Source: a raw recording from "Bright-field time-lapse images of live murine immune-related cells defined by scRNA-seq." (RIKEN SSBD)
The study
Single live mouse cells were filmed in bright field, then isolated by an automated cell picker and profiled by single-cell RNA sequencing, which gave each cell its type. One set covers three cell lines (T cell, leukemia, hematopoietic progenitor), apparently imaged as a mixture (inferred from the file name); another covers primary blood CD4+ T, CD8+ T and B cells.

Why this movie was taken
It is one of many single-cell recordings, collected so that each cell's label-free images can be paired with its sequencing-defined type. This cell was typed as the hematopoietic progenitor line. Nikon Ti2-E, 20x objective, one focal plane, greyscale; brightness is optical contrast and depends on focus, not a reporter. There are 30 frames, 1 min apart, 0 to 29 min. The single panel is a 32 x 32 µm crop, enlarged 4x from 100 x 100 px (0.08 µm per pixel as shown), so fine detail is limited. The crop appears to be re-centred on the cell in each frame, so travel cannot be measured. No treatment or stimulus is recorded; medium, temperature and substrate are unknown.

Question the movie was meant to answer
No specific question is recorded for this movie; in general, what do the shape, outline and internal texture of a cell of this type look like over half an hour, and do they change?

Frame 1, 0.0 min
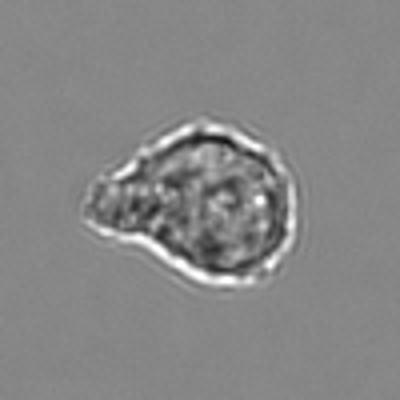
This is a single mouse hematopoietic progenitor-line cell, and it is already polarized: a broad body tapers into one blunt, narrow extension, so the cell is about 17 µm long and 13 µm across the body. In blood-lineage cells generally, a thin actomyosin cortex under the membrane pulls the cell toward a sphere. Local actin polymerization, or cortical weakening that lets pressure push out a bleb, breaks that symmetry, while adhesion and rear contraction can draw out a tail. The smooth, concave shoulders where body meets extension suggest a cortex supporting a sustained asymmetry, but one frame cannot tell a leading protrusion from a trailing uropod.

The contrast is refractive, with no molecular label. The wide body probably houses a large nucleus, as expected of a progenitor, though no nuclear envelope can be traced with confidence. Granular texture continues into the extension, so it holds organelle-bearing cytoplasm and is not a thin, clear lamella. The small, highly refractile spot near the far side of the body may be a vesicle or lipid droplet. The continuous outline, without ballooning or fragmentation, fits an intact cell.

With no recorded stimulus, the recording tests whether this polarity persists, reverses or relaxes over half an hour. Re-centring hides any migration.

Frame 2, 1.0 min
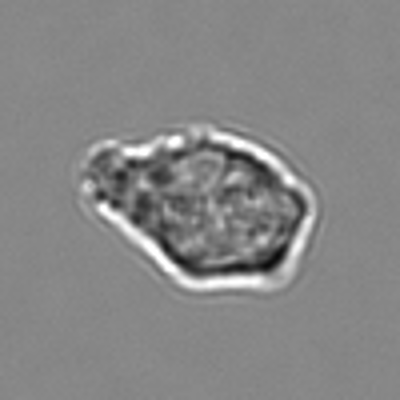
The progenitor cell keeps its polarity but rebuilds its outline within a minute, so the shape is actively maintained. The rounded body has become angular, with nearly straight edges meeting at blunt corners opposite the extension, and the cell has lengthened to about 19 µm. In motile leukocytes generally, actin turns over within tens of seconds, fast enough for this. The corners are probably local protrusions or adhesion points with cortex pulled taut between them; the paler, softer margin at one corner may be a thin new protrusion.

The extension persists and has swung toward one flank, its tip now knobbed and its neck irregular. Local contraction or small blebs could explain that, though rotation of the whole cell may contribute to the swing. The refractile spot in the body is no longer distinct, probably because the organelle moved or left focus. Which end leads is still unresolved.

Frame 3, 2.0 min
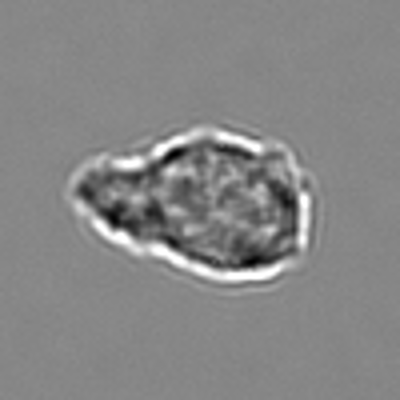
The progenitor cell keeps its long axis but moves its protrusive activity around the broad end. The corner with the soft, pale margin a minute ago has been largely drawn in and rounded, while the opposite corner of that end now carries a thin, weakly refractile rim that bulges past the neighbouring edge. This is probably a small lamella or bleb forming as another retracts; a local change in the height of the edge could look similar.

The extension has lost its knobbed tip and become a cone, realigned with the body and set off by shallow indentations on both flanks. Cortical contraction at its base could produce this neck, perhaps around the bulk of the nucleus. Dense granular cytoplasm still fills the cone. With margin remodelling at the opposite end, this leans toward a uropod-like rear, but without measured travel that remains a guess. Length stays near 19 µm, so the cell is reshaping more than elongating.

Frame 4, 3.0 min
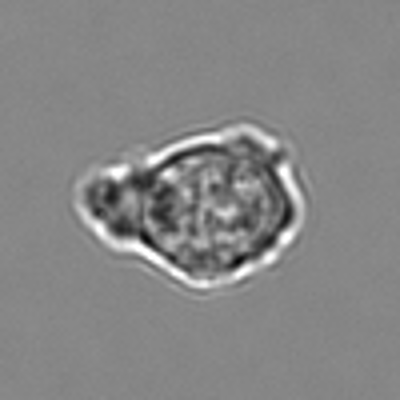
The progenitor cell draws in slightly along its axis, from about 19 to 18 µm, while its body broadens and rounds. The extension is now a shorter, blunter lobe, and the neck is sharper on one flank. Cortical contraction is a likely cause, with cytoplasm shifted into the body, though a change in cell height could contribute.

The soft-edged protrusion at the broad end has grown into a low cap, now extending farther along the flank and ending at a small notch. A dark arc continues the body's curve beneath it. This arc could be residual cortex under a bleb, where pressure has lifted the membrane, or simply the body margin beneath a thin lamella. The formerly flat end now bows outward.

A faint curved line also crosses the neck, closing off a rounded body. It may be the edge of the nucleus, which would place the nucleus in front of the neck, but a refractive fringe could look the same. The polarity persists, with the organelle-rich lobe still opposite the remodelling margin.

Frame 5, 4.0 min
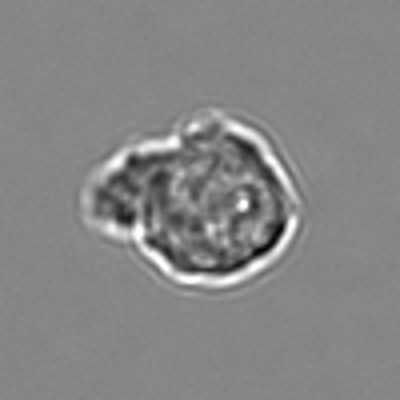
The progenitor cell keeps moving its protrusive activity, and the small flank protrusion now sits closer to the extension. The former cap and notch have given way to a smooth, nearly straight edge, while a short, ragged bulge stands beside them on the same flank. The cap may have been carried along by cortical flow toward the extension, or it may have retracted as a new bulge formed. One-minute sampling cannot separate these, and some cell rotation is possible. The body's dark margin is interrupted beneath the new bulge, so there is no clear sign here of the residual cortex suggested earlier.

The extension broadens at its base: the neck fills in on the bulge's flank but cuts more sharply on the other, suggesting uneven cortical tension. The cell shortens by almost 1 µm, to about 17 µm, and the body widens to about 14 µm. A highly refractile spot is again distinct in the far half of the body, probably a vesicle or lipid droplet back in focus. Polarity weakens slightly but persists.

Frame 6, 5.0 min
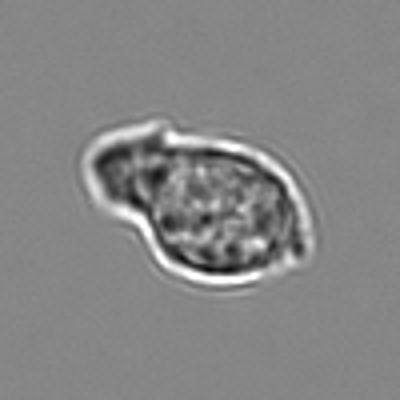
The progenitor cell re-elongates and starts a new protrusion at its broad end, while the older flank bulge ends up near the extension. Length rises from about 17 to 19.5 µm as the body narrows to roughly 11-12 µm. The bulge has given way to a stepped shoulder at the extension's base, about 3 µm nearer its tip. That fits the earlier idea of cortical flow from broad end to extension, at roughly 3 µm per minute, but retraction plus a fresh bulge would look the same.

A low cap now covers part of the broad end, with a dark arc beneath and a notch at its corner, resembling the cap at 3 min. Repeated budding there suggests a protrusive front, with the extension as rear, but without measured travel this stays provisional.

The neck's far flank has opened into a smooth concavity, and a curved line again crosses the neck. Its recurrence makes a nuclear edge more plausible. The compact refractile spot is no longer distinct.

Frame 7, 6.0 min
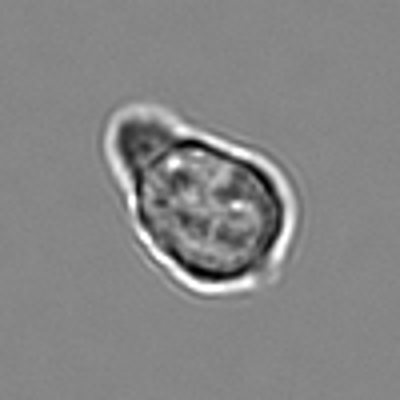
The progenitor cell rounds up its body and draws in along its axis, from about 19.5 to 18 µm, while keeping a single extension. Cortical contraction probably drives this: the cap at the broad end is gone, leaving only a faint, soft gap in the margin near its old corner. The stepped shoulder and deep concavity beside the extension have smoothed into nearly straight flanks. The long axis has turned by roughly 20-25°, which could be cell rotation or a swing of the extension.

The extension is now a short, smooth dome with less visible granularity than before, so it may be thinner, partly out of focus, or organelle-poor. A dark line crosses its base and continues the body's own dark margin. This weakens my earlier nuclear-edge reading: the line could equally be body cortex beneath a bleb-like lobe or a thicker body overlapping a thinner one. With the opposite cap lost, the front-rear assignment is also less secure.

Two compact refractile spots, probably vesicles or droplets, now stand out in the body; a focus change could have revealed them.

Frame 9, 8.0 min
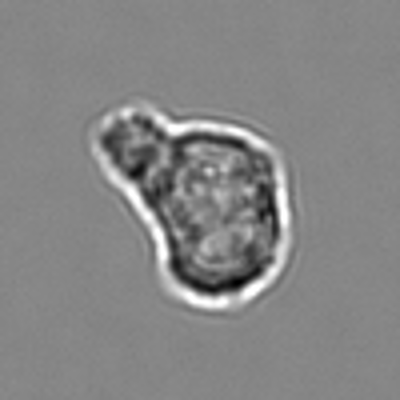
The progenitor cell remodels in two steps, first bracing into an angular shape, then bending into a narrower, asymmetric one. At 7 min its broad end has several blunt corners, two with small faint breaks in the margin, probably short-lived protrusions or adhesion points. By 8 min they have smoothed into a rounded end, while the body narrows from about 12-13 to 10 µm and total length recovers to about 19 µm. One flank now curves smoothly into the extension and the other meets it at a sharp notch, suggesting uneven cortical tension, though cell rotation could contribute.

The extension pinches into a knob, then fills with coarse granular texture, and the line across its base is gone by 7 min. Organelles may have entered as a barrier-like cortex dissolved, but refocusing could also restore the texture. Either way, my 6 min suggestion of an organelle-poor lobe does not describe a lasting state.

A smooth oval patch near the broad end may be a vacuole or part of the nucleus. The extension persists, but which end leads remains unresolved.

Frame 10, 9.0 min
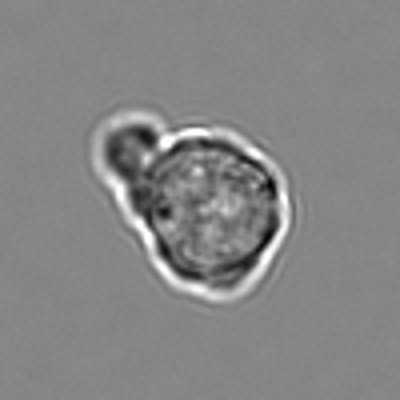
The progenitor cell rounds up its body again and shortens from about 19 to 18 µm, probably through cortical contraction. The tapered body is now nearly circular, about 11 µm across, and a low cap has reappeared at the broad end. The cap has a dark arc beneath it, as at 3 and 5 min. Rising pressure could have pushed it out as a bleb through a weak patch of cortex, but a thin lamella remains possible.

The extension narrows to a knob, cut off by a deeper notch on one flank but still joined along the other by a strip of dark cytoplasm. Dark patches around a paler centre replace the evenly spread granules of a minute ago, so organelles may have shifted within it, although its soft outer edge means that defocus could contribute. The line across its base also returns, as at 6 min, and with the arc under the cap nearly completes a ring around the body. This ring could be body cortex or the edge of a large nucleus.

The refractile spot persists, whereas the smooth oval patch is gone. The patch may have been only a passing arrangement of cytoplasm, or a vacuole or part of the nucleus that has left the focal plane.

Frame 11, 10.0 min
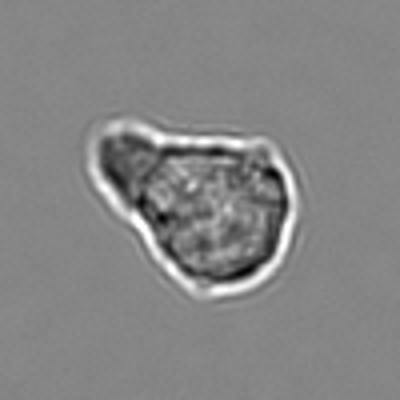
The progenitor cell braces into an angular shape again, shifting its protrusive activity around the broad end while its length stays near 17-18 µm. The 9 min cap is largely resorbed, leaving a small soft gap, and a blunt corner with a weak, mottled margin has formed on the opposite side of that end. Between this corner and the extension, the curved flank and deep notch have become a nearly straight edge about 8 µm long. Cortex probably pulled taut between the two, perhaps with the corner adhering, though cell rotation may contribute.

The extension re-broadens from a knob to a wide lobe, so the pinching was reversible and did not lead to fragment release. A line still crosses its base after the notch has filled, but the rest of the ring has flattened with the flank. This favours body cortex or a thickness step over a rigid nuclear edge, although nuclei can deform. The refractile spot persists.

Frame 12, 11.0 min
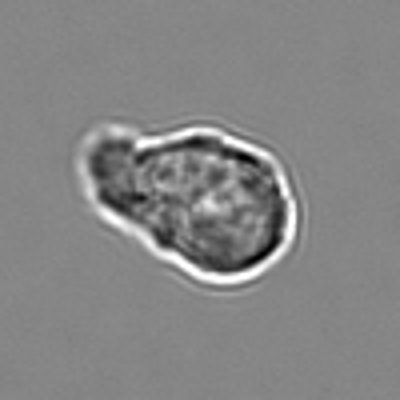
The progenitor cell releases its angular, braced shape and bulges outward along the flank that was pulled straight a minute ago. The blunt corner at the broad end has rounded off, and a low bulge now sits about 3 µm closer to the extension, bounded by a small step in the margin. Cortical flow may have carried the corner there, as suggested at 4-5 min, but retraction plus a fresh bulge fits equally well. The soft gap on the broad end's other side has also closed, so these protrusions last only a minute or so.

The extension narrows again behind a sharp notch on the bulge's flank, while dark cytoplasm still joins it to the body on the other. Its outer rim stays softer than the rest of the margin, as it has for several minutes. The tip therefore probably lies above or below the plane of the body's edge, perhaps lifted off the substrate as uropods often are in other leukocytes, although thinning could look similar.

The line across its base has faded to fragments, again arguing against a fixed barrier. Length stays near 18 µm, so polarity persists.

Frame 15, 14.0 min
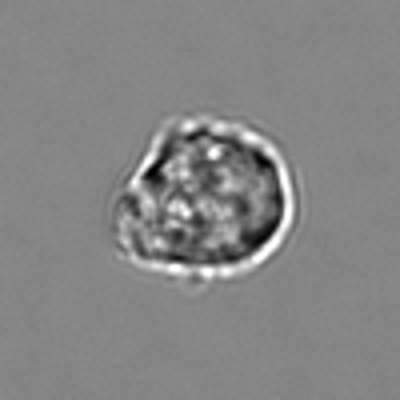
The progenitor cell loses most of its polarity as its long-lived extension collapses toward the body. At 12 min the extension is smaller but intact. By 13 min it has a broad base and ragged, knobbed margin, yet the cell is still about 18 µm long. Within the next minute the cell shortens to roughly 15 µm and becomes a rounded body with one low, rough-edged lobe. Its projected area falls by about 15% in that minute, so the cell has also become taller or tipped up and has not merely reshaped in the plane. Weakened adhesion followed by actomyosin contraction would fit this slow-then-fast course, though tilting toward the optical axis could also shorten the outline.

The lobe lies well around the margin from the former extension, so either the cell turned or a new lobe formed. Beading along much of the outline and a faint bud on one flank probably reflect small blebs or membrane folded up as the surface shrank; cells that round up quickly store their excess surface in bleb-like protrusions and folds (PMC4807848). Several refractile granules cluster beside the lobe, perhaps organelles carried back, although a focus change could sharpen them and the beading. The outline remains largely continuous without ballooning, so cell death is not indicated.

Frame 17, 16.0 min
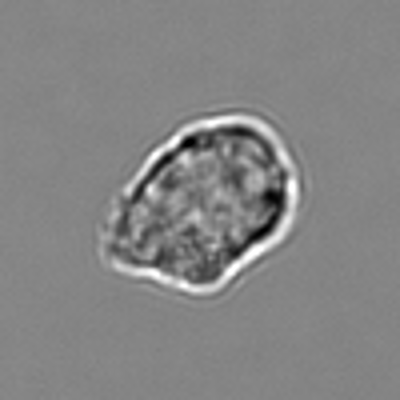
The progenitor cell starts to recover its long axis after the collapse, lengthening from roughly 15 to 16.5 µm along the line set by the lobe. The recovery comes almost entirely in the last minute, when projected area also rises by about a fifth. That is more than a change of outline in the plane, so the cell has probably flattened or spread again, or tipped back. The lobe keeps roughly its position from 14 to 16 min, so it outlasts a single bleb cycle, but three frames cannot show that the new axis is stable. By 15 min the faint bud and most of the beading are gone, and the flank beside the lobe has straightened, as if the cortex had regained tension. Such fast smoothing fits reversible blebs or folded surface membrane and argues further against death.

A shallow, ragged cap on the far side of the cell at 15 min is gone by 16 min, when a blunt corner about 3-4 µm across juts from one flank between shallow concavities. Finely granular cytoplasm fills it, so local cortical weakening or adhesion may have shaped it. It lies near the former bud, but the smooth flank at 15 min argues against continuous growth.

The lobe's margin stays soft, with a dark line beneath it like those under the earlier caps, so it could equally be a front or a rear. Coarse interior mottling has softened, probably mainly through refocusing.

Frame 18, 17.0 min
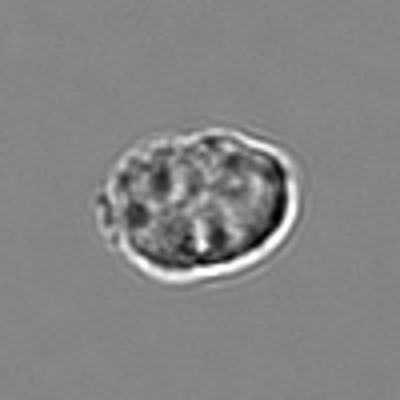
The progenitor cell dismantles its new axis within a minute, pulling in the blunt flank corner and much of the tapered lobe to become a broad oval about 16 by 12 µm. Cortical contraction probably drives this, and the apparent axis turns by roughly 30°, although whole-cell rotation may contribute. An axis held for three frames was therefore still short-lived.

At the lobe end, only a thin, knobbed blister about 4 µm long remains outside a newly closed body margin. It could be a remnant of the lobe or a fresh bleb. The flank beside it, sharp and taut at 16 min, is now soft and ragged, suggesting small blebs or a locally weakened cortex, though tilt could also soften it.

Several dark, round patches 1-2 µm across appear inside, possibly vacuoles or surface blebs seen face-on; refocusing could also reveal them. A short refractile streak near the retracted corner meets a slight dent in the margin, so it may be a membrane crease or an organelle.

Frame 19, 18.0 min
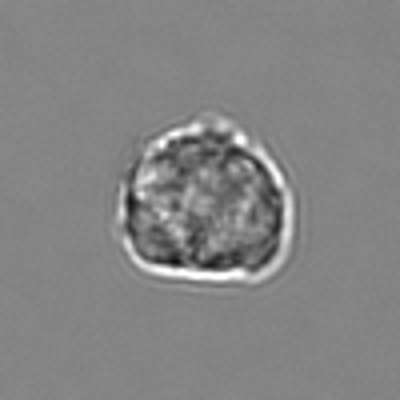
The progenitor cell loses its remaining long axis, going from an oval of about 16 by 12 µm to a nearly equal-sided shape about 14 by 13.5 µm. Its projected area changes little, so cytoplasm is probably being redistributed as the cortex contracts along the old axis, although rolling of the cell could also do this.

The rounding is uneven. The flank that was dented has become a straight edge about 8 µm long, suggesting taut or adherent cortex. At one end of this edge a small notch marks a low cap with a dark arc beneath, like the earlier caps. Opposite, the soft flank has peaked into a pale, knobbed bulge about 3 µm wide between beaded margins, probably small blebs or folded membrane. The blister at the former lobe end has shrunk to a thin rim, so protrusion continues at several sites without one dominating.

The refractile streak disappears as the dent flattens, favouring a membrane crease, though focus may contribute. The dark round patches are gone too. They may have been short-lived, but vacuoles that moved out of the single focal plane would vanish in the same way.

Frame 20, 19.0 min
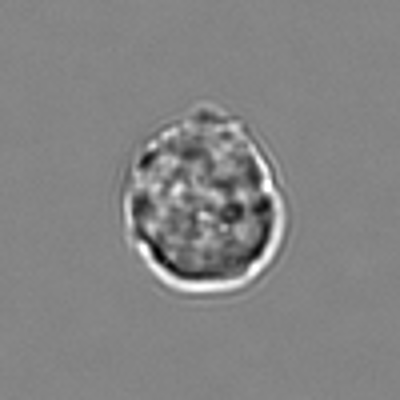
The progenitor cell becomes weakly tapered, turning from nearly equal-sided into a shape about 15 by 13 µm with the knobbed bulge at its narrow end. Projected area changes little, so cytoplasm is probably being redistributed, with the flanks drawn in and the ends pushed out. A change in cell tilt could also do this. One frame cannot show whether the cell is re-polarizing or only fluctuating. The straight edge opposite the bulge has relaxed into a smooth, sharply outlined arc, so any taut or adherent cortex there was short-lived.

The bulge remains a low peak, while the beaded, weak margin now spreads over most of the narrow half. Small blebs or a locally weak cortex would fit, but tilt out of focus could soften this edge too. On one flank, the low cap persists between two kinks in the margin, as does the thin rim on the other.

Dark round patches reappear, including one about 1.3 µm across with a paler centre, probably a vesicle or vacuole. Such bodies could be lasting structures that drift through focus.

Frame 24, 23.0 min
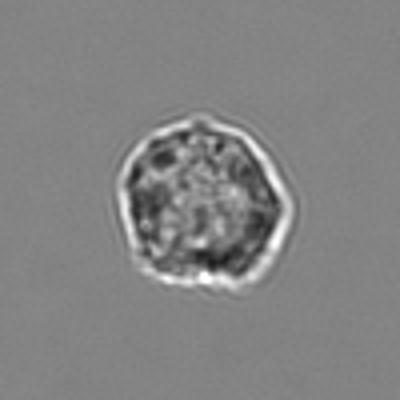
The progenitor cell loses its weak 19 min taper and keeps switching among short-lived protrusion sites. Its length falls from about 15 to 14 µm by 22 min, after a ragged, nearly round outline at 21 min. By 23 min it is about 14 µm across in both directions, with nearly straight edges between blunt corners. The 19 min taper was therefore a brief fluctuation.

The tapered peak gives way at 20 min to a broad cap with a dark arc beneath, while the opposite end becomes pointed. The former narrow end is ragged at 21 min, then sharp again at 22 min as a beaded corner appears on a flank. That corner is smooth a minute later, and irregularity moves to the side opposite the former peak. Local actin polymerization or blebbing followed by cortical repair would fit, although rolling could also move these sites.

At 23 min a paler, finely granular centre is surrounded by darker patches, possibly nucleus and peripheral organelles, but no nuclear edge is secure.

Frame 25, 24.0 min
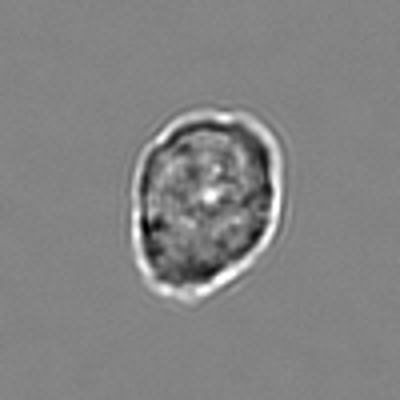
The progenitor cell breaks its near-round symmetry again, lengthening from about 14 to 15.5 µm and narrowing from about 14 to 12 µm within a minute. Projected area changes little, so cortical contraction around the flanks has probably pushed cytoplasm toward the ends, although tilting or rolling could contribute.

The ragged side becomes the narrower end, with a small pale point at its tip, while the blunt flank corner smooths away and a nearly straight edge about 8 µm long runs to that tip. A soft, irregular margin also preceded the taper at 19 min, so locally weak cortex may favour where an end forms. The opposite, broader end carries a low cap with a dark arc beneath and a notch at one side, like the earlier caps. After the 19 min reversal, one frame cannot show lasting polarity.

A compact refractile spot stands out centrally, probably a vesicle or droplet returning to focus. The pale-centre pattern has blurred, weakening my 23 min nuclear reading.

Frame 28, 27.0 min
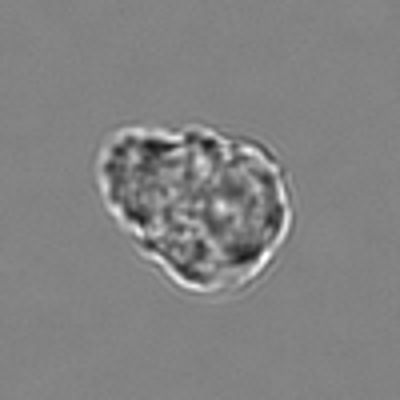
The progenitor cell re-forms a broad, organelle-filled lobe, its first with indented shoulders since the 14 min collapse, and now measures about 16.5 by 12 µm. By 25 min a ragged, granular lobe has emerged about 60° around the margin from the 24 min tip, while the body keeps a crisp margin. A minute later that end carries a smooth, clear crescent about 3 µm deep with a dark arc beneath it. By 27 min the arc is gone, coarse granules fill the lobe and indentations mark both flanks.

The last step resembles 6-8 min and would fit a bleb or lamella opening ahead of a cortical barrier, followed by organelle entry. However, the lobe was already granular before the clear crescent appeared, and its direction turns by about 50° between 26 and 27 min. Rotation, refocusing or a fresh lobe at a new site is therefore at least as likely. A thin cap appears and disappears at the opposite end, and a soft pale margin now lies on another flank.

A neighbouring cell enters the crop at 25 min and is gone by 27 min, shifting by roughly 8-10 µm relative to this cell between 25 and 26 min. That relative speed is within reach of a crawling leukocyte, but which cell moved, or whether fluid carried one, is unknown.

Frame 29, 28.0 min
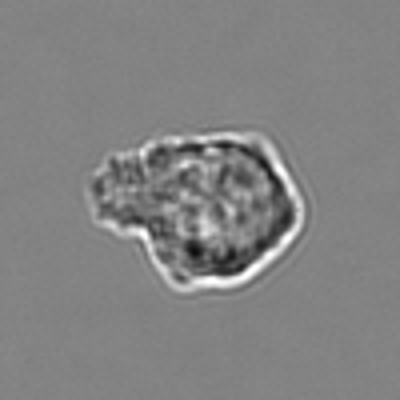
The progenitor cell strengthens its renewed polarity, narrowing the broad lobe into a distinct extension as total length rises from about 16.5 to 17.5 µm. The extension is now roughly 5 µm long and 6 µm wide. One shallow flank indentation has deepened into a sharp concave shoulder and the other has become a ragged step. Contraction at the lobe's base probably formed this neck and pushed cytoplasm outward. Granular texture still fills the extension, while its beaded margin suggests small blebs or folded membrane. The axis has turned by about 25°, so cell rotation may contribute.

The opposite end has braced into straight edges 6-7 µm long between blunt corners, much like the cell at 1 and 7 min. The soft pale flank margin has become sharp, suggesting that the cortex there closed up or tightened, though refocusing could help. A pale wedge fills one corner outside a dark inner arc, probably a small cap.

This near-return to the early shape shows that the 14 min collapse was reversible, but not which end leads.

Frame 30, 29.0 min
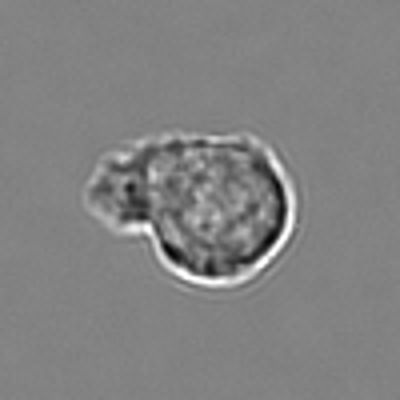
The progenitor cell keeps its renewed extension while its braced body rounds up, shortening slightly from about 17.5 to 17 µm. The blunt corners and straight edges at the broad end have relaxed into a smooth arc about 12 µm across, probably as cortical tension evened out. The small corner bud near the extension has also been drawn in, leaving a sharp notch where body and extension meet.

On the opposite flank, the ragged step has merged into a soft margin about 8 µm long with a thin dark line beneath it. Shallow blebbing or a thin lamella would fit, as could tilt. A faint boundary again crosses the extension's base, nearly closing a circle around the body, as at 9 min. Its return as the body rounds fits body cortex or a thickness step, though a nuclear edge remains possible. A dark granule lies just beyond it, so the extension still holds organelles.

Over half an hour, polarity proved recurrent but not fixed; the leading end remains unresolved.

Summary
This hematopoietic progenitor-line cell continually breaks and restores its symmetry. Cortical contraction probably rounds the body, while actin-driven protrusion, blebbing or adhesion draws out parts of the margin; none of these was labelled. From 0 to 12 min the cell kept one blunt extension filled with granular cytoplasm. Its length varied between about 17 and 19.5 µm, and its body alternated between angular and rounded forms. Shallow caps formed and vanished within a minute or two, mostly opposite the extension. At 13-14 min the extension collapsed: the cell shortened to about 15 µm and its projected area fell by about 15%, so it also became taller or tipped. A tapered lobe at 14-16 min and a peak at 19 min did not last, and at 21-23 min the cell was almost round (about 14 µm). From 24 min it lengthened again, and by 27-29 min it had rebuilt a granule-containing extension, ending about 17 µm long with a projected area close to that at 0 min. Rolling, tilting and focus could contribute to individual changes. Which end leads was never resolved.

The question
The movie partly answers the question, for one cell. Shape and outline clearly change: the cell is pear-shaped at 0 min, elongated and necked at 5 and 11 min, shortened by 14 min, almost round at 21-23 min and extended again at 28-29 min. The margin ranges from smooth and sharp to angular, capped or beaded. Internal texture stays granular, with intermittent refractile spots and dark round patches. The pattern rearranges so much between most frames that granules cannot be followed, and refocusing in a single plane prevents attributing this to organelle movement. No nuclear edge is secure. This movie cannot show whether the behaviour is typical of the line, distinguishes it from the other cell types, or accompanies migration. Two other recordings of the same line suggest wide variation: one cell stayed elongated throughout, while another kept a small, out-of-focus knob in nearly every frame as its outline cycled between rounded and pointed. One T-line cell stayed nearly round.

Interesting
1. Polarity collapsed and returned without a recorded stimulus (12-14, then 24-29 min). This could reflect self-organized polarity, or adhesion lost and regained; the drop in projected area at 13-14 min fits lost adhesion but also tilting. I am confident of the outline change, less so of its cause. Test with volumetric imaging of F-actin and myosin, varied substrates and myosin inhibition.

2. Clear-looking lobes with a dark line at the base were followed by granular ones within one or two minutes (6-8 and 26-27 min). A bleb may open ahead of a cortical barrier that then dissolves, letting organelles enter. Confidence is low: the rise in texture at 6-8 min is modest, the later lobe was already granular at 25 min and changed direction by about 50° at 26-27 min, and refocusing could look the same. Test with membrane, actin, nuclear and organelle markers in fast z-stacks.

3. Soft or ragged margins preceded new narrow ends (18-19 and 23-24 min), so locally weak cortex may bias where an end forms. Confidence is low: there are few events, neither the 19 min peak nor the ragged margin at 21 min led to a lasting end, the lobe at 25 min arose about 60° away from the 24 min tip, and tilt is possible. Test by tracking cortical actin and membrane-cortex linkers in many cells, or by locally ablating cortex.

